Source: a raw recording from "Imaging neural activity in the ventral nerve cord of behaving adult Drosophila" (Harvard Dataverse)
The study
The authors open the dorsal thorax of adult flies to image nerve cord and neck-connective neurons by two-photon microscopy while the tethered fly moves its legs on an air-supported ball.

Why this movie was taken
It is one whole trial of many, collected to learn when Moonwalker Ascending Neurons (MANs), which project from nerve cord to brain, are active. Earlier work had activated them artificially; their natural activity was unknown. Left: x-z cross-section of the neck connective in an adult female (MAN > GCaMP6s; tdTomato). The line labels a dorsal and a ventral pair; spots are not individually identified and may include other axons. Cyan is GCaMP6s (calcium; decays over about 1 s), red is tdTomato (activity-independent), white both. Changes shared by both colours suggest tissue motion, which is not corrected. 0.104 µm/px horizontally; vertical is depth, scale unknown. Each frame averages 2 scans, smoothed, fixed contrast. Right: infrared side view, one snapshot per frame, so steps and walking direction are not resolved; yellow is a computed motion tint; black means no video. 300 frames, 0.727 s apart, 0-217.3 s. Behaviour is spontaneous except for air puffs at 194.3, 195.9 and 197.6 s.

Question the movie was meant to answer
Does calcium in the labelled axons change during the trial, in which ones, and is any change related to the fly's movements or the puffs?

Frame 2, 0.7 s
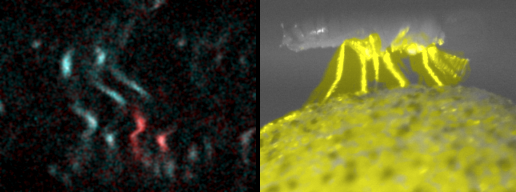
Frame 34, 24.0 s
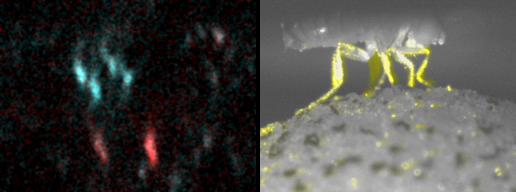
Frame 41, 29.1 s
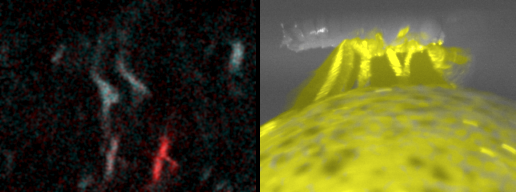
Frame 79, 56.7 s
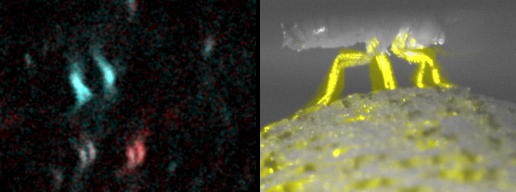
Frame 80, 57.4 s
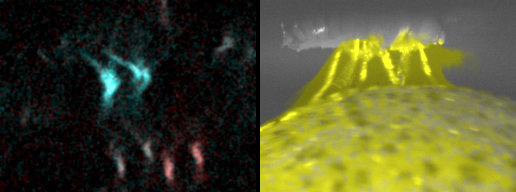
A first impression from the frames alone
Sustained fast walking may lower dorsal-pair calcium, making a second kind of low distinct from rest. Seen: at 5.8, 12.4, 29.1-30.5, 55.2 and 61.8 s the ball is heavily tinted or streaked and the pair is near balance or tdTomato-dominated. At 37.1, 56.7, 67.6, 85.0 and 98.8 s the ball is less tinted or slower and the pair is GCaMP6s-rich. The pair is high at the burst at 57.4 s and near balance by 61.8 s, as if fast running emptied it. Exceptions are 137.4, 210.8 and 217.3 s, where strong ball motion accompanies high calcium. Inference: calcium may be highest in slow, hesitant or pushing movement and fall in sustained fast (perhaps forward) running. This would explain lows during walking that the lag rule leaves open.

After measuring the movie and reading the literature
Dorsal-pair calcium fades during some uninterrupted walking
In three of four tethered flies, calcium in a pair of axons running from nerve cord to brain could fade while the fly kept walking, but it fell no faster than at rest and did not track a rough measure of walking speed, so there is no support for fast running switching it off.

The test that would decide this claim, calcium against signed ball velocity, cannot be run on these movies. The tests that could be run do not support fast running as a cause of low calcium.

These dorsal axons carry a slow signal, often high in movement and low in prolonged rest. The reader saw that it can also be low during hard walking. That is real: here the ratio falls through 11-17, 29-33 and 58-63 s of continuous ball motion. Similar lows occur in 2 of 3 other flies, reaching the resting floor, so they are not a distinct level; the third fly has almost no long runs. The fall does not depend on how the pixels are chosen.

Speed, measured as horizontal motion blur, does not explain it. The reader's frames split by blur because they were selected; all 54 fully tinted frames in that interval give rho 0.07, and lags up to 5 s change nothing. Two results lean the other way: speed averaged over 3 s has a weak negative relation in this fly (P about 0.12), and fly1 declines with time in run (P = 0.04; not significant in the other two testable movies). Blur is one noisy, unsigned snapshot per frame, so a weak effect could be missed.

If running emptied the signal, it should drop faster in walking than at rest. Starting from matched levels, it drops more slowly in walking in all 11 comparable bins across 4 movies, though some bins are small and frames overlap. Nor does speed predict the slope that follows. The plain reading is that drive to these axons is intermittent, and that signal runs down when events are sparse.

What the events are is only partly answered. Rises out of walking are followed by slowing in 7 of 9 cases here and 7 of 7 in fly1, but in 1 of 2 in fly2 and 2 of 10 in fly5, so slowing is not a general trigger. Splayed legs are visible at some rises, resembling the six-leg pushing of the source paper, but I could not classify or count pushing. Passive decay is inferred.

The nearest paper I opened, PMC10076225, reports that these neurons encode pushing and backward walking more strongly than forward walking. Lows in plain walking are expected from that. What is left is descriptive detail on the time course in four flies.

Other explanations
1. Fast running actively lowers the pair (the reader). For: selected frames; weak averaged trend in main (rho -0.29 to -0.45, P 0.11-0.12); time-in-run decline in fly1 (P = 0.04). Against: instantaneous and lagged blur tests null in main, fly1 and fly5; falls gentler in walking in 11 of 11 bins; speed does not predict slope. About 6%.
2. Direction or manoeuvre: low in forward walking, higher in backward walking or pushing. For: PMC10076225 reports this ordering for MANs. Against: direction cannot be read here. Compatible with the ordinary reading; about 15% as the main factor.
3. Rises reflect slowing or stopping in general. For: main 7 of 9, fly1 7 of 7. Against: fly5 2 of 10 and fly2 1 of 2; in fly2 rises accompany starts. About 6%.
4. Motion, focus, averaging or display artefact. Against: mask choice does not matter, red is comparatively flat and the ratio recovers after the puffs. About 3%. Two-scan averaging and the 0.73 s frame do limit speed and event timing.

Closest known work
PMC10076225 (opened, passages), nearest: MANs encode pushing and backward walking prominently and forward walking more weakly, with forward walking often co-occurring with pushing. Same: ordinary walking need not drive the cells strongly. Left over here: level-matched fall rates and time course within runs, a detail rather than a new result.
PMC6197219 (opened, source): events tied to six-leg pushing; no speed relation in the text read.
PMC11446846 (opened, passages): BRK ascending neurons, a different type, active in ball-pushing and grooming.
PMC7710706 and PMC10168698 (not opened; search openings only): circuits downstream of descending MDNs; brain-wide activity in walking. Different measurements.

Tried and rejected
Tint as speed: saturates. Total ball sharpness: confounded by tint contrast, replaced by blur anisotropy. Blur vs ratio at lags 0-5.8 s: null in 3 movies, sign-changing in fly2. Motion traces convolved with decay kernels: 'any motion' r 0.78 in main, 0.33 in fly1, 0.72 in fly2, 0.50 in fly5 at 4 s; partial tint 0.57 in fly1 but -0.10 in fly5, so no single motion class explains all. Sustained-fall fits: walking -0.27 (n=5) vs rest -0.41 (n=3) in main, P = 0.036, too few, replaced by level-matched slopes. Event-aligned blur: no consistent change except at starts in fly2. Ball-edge height as push detector: too noisy (right-edge sd 10-20 px). General slowing as trigger: fails in fly5. Signed direction, pushing classifier, ball velocity: not available.

